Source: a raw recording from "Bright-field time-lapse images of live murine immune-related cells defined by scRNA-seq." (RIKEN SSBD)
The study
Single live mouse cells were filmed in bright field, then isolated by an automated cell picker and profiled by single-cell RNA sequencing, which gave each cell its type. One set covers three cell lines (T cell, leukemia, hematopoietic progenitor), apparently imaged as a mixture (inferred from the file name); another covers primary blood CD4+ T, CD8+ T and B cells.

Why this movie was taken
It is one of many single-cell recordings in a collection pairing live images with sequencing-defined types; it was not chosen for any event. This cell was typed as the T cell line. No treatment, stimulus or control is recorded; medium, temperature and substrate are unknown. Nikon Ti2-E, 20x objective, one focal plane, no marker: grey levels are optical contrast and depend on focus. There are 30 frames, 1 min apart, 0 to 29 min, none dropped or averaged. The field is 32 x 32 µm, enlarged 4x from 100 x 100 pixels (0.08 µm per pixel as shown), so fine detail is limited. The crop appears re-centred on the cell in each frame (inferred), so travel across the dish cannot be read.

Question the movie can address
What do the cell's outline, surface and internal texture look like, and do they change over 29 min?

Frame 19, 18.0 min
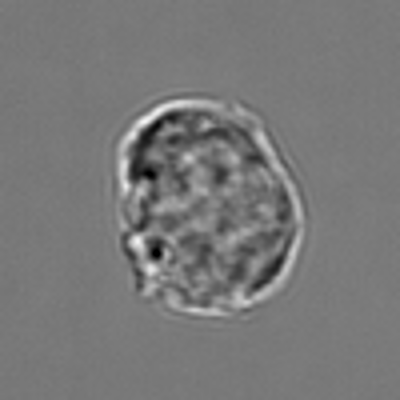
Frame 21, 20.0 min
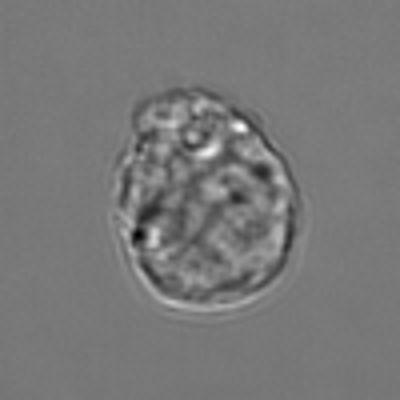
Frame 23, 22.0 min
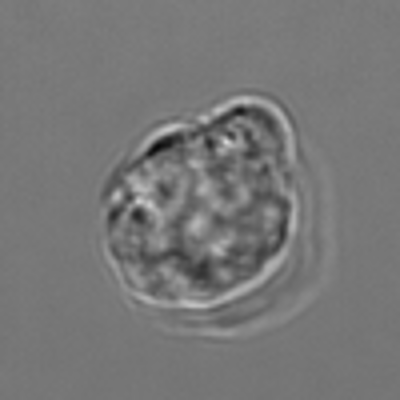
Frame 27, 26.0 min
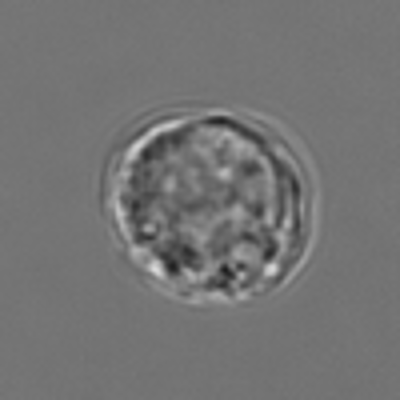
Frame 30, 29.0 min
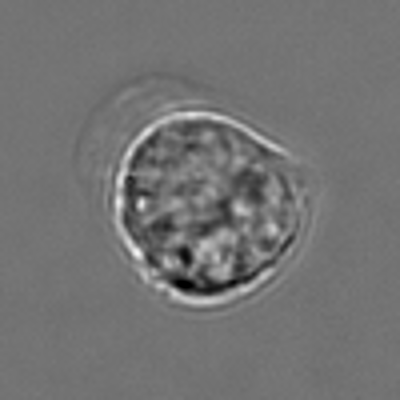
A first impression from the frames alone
The filmed cell may have been replaced by its neighbour during the overlap, so the sequenced cell may not be the one filmed at the start. Frames: at 24 min two cell-sized outlines overlap, and this is the only frame in which the subject lies clearly off the crop centre (by roughly 5 µm). One minute later a single body is centred. At 24 min the probable original has a dark outer edge and lies on one side of the neighbour. At 27-29 min the defocused cap has a dark outer edge and lies broadly on that same side of the focused body. Inference: the automated centring lost the original when the outlines merged and then locked onto the neighbour. The two cells may also have been picked together, which would make the transcriptome a doublet. The type label would then belong to the other cell or to both. This is not proved, because both cells could have changed height as they crossed.

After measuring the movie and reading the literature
Filmed cell may have swapped with its neighbour
In this half-hour film two similar-sized cells pile on top of each other at 24 minutes, and the pictures cannot settle whether the cell shown afterwards is the one followed before or its neighbour, so the gene-expression label for this one film should be treated with caution.

The tests that would decide this could not be run: no full field, z-stack, picker coordinates or transcriptome is given. The two substitutes I could run were inconclusive.

What is seen, in one movie: a T-line cell about 16 um across is followed until a blurred outline appears at its lower right, faint at 19 min and clear from 21 min. At 24 min two full-sized cells overlap. This is the only one of 30 frames in which the subject is off centre: the merged mask is 7.6 um away, against a median of 0.29 um. A minute later one main body is centred, and from 27 min a blurred cap lies at its upper left.

Is it still the same cell? The second outline has a bright rim in 4 of 4 measurable frames before the overlap and a dark rim in 3 of 3 after it. At 24 min the upper-left body, matching the original in side and shape, is strongly dark. If bright and dark rims mean opposite sides of focus, the original drifted out of focus and the crop stayed with the neighbour.

That step is weak. The bright outline was measured at lower right and the dark cap at upper left, so I tested for a side effect. Other movies show no such bias (0 of 134 frames), but the lone original shows dark upper left with bright lower right in 3 of 19 frames, and at 24 min both cells carry both signs. The original also recovered from dark-rim episodes by itself. Sideways motion fits a plain crossing, and at 25-26 min the outlines are too concentric to follow. Crop motion read from fixed camera noise fails at the decisive step: peak 3.87 against a null of 3.96. I therefore lower the swap to even odds.

Averaging or blending is unlikely to have made the overlap, since background noise at 24 min equals that of adjacent frames. Cropping is different: the depositors' 32 um crop could by itself cause the off-centre frame, and it hides the tracks needed to settle identity.

None of five other movies shows a certain swap. One leukemia movie (plate16_77) ends centred on a small body beside a large one, which may be part of the same cell.

Doublet and wrong label are untested; if both cells were T-line, the label holds by type. The dataset's paper was not found. The nearest paper opened, PMC11809811, already describes identity errors in tracking motile T cells. What is left is one possible instance: a quality-control note, not biology.

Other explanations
1) No swap: the neighbour crosses from lower right to upper left and the original briefly defocuses and recovers. For: monotonic side-to-side crossing; the original did recover from dark-rim episodes unaided. Against: if rim sign does mean height, the cells must exchange sides of the focal plane in 1-3 min while overlapping, or separate and restack unseen. About 0.4-0.45.
2) The late cap is a third cell. Only two outlines are ever seen. About 0.05.
3) Frame 25 is a blend, averaging or compression ghost. The record says no frames were averaged; a neighbour is visible before and after; background noise at frame 25 (0.81) matches its neighbours (0.80-0.90), not the drop expected from averaging two frames. Under 0.03.
4) The off-centre frame is a cropping error (interpolated or mis-detected position): possible; a held crop finds no support (zero shift 2.2), interpolation cannot be excluded. It bears on tracking, not on identity.
5) Doublet or wrong label: no data. If both cells were T-line, the label is right by type even after a swap.

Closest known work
Nearest opened: PMC11809811 (passages; DeepKymoTracker). Same: tracking of motile T cells is prone to misidentification and a single identity swap corrupts downstream inference. Differs: lineage tracking, no stacked pair judged by focus, no transcriptome. Left as new: only this one unresolved instance in this dataset.
PMC7655825 (passages; SCOPE-seq2): measures image-to-transcriptome linking error (0.8%, earlier 3.9%) and multiplets; microwells and beads, no time-lapse tracking.
PMC11081631 (passages; ALPS on RPE cells): photographs and picks single cells before RNA-seq; human cells, pictures not movies; no swap in the passages read.
PMC6065389 (passages): bright-field contours change intensity profile through z; does not establish the sign rule used here.
PMC12935997 and PMC6397148: not opened, abstracts only.

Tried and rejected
Absolute tracks from fixed-pattern noise: most early steps recovered, decisive step below its null; a stricter filter lost several true peaks. Rim polarity as a height marker: consistent in sign but confounded by side and ruffling. Vesicles: ring-like vesicles at the top of the original (frames 20-24) and at lower right at frame 26, not traceable through frame 25. Area: similar before and after. Frame blend: not supported by the noise level.

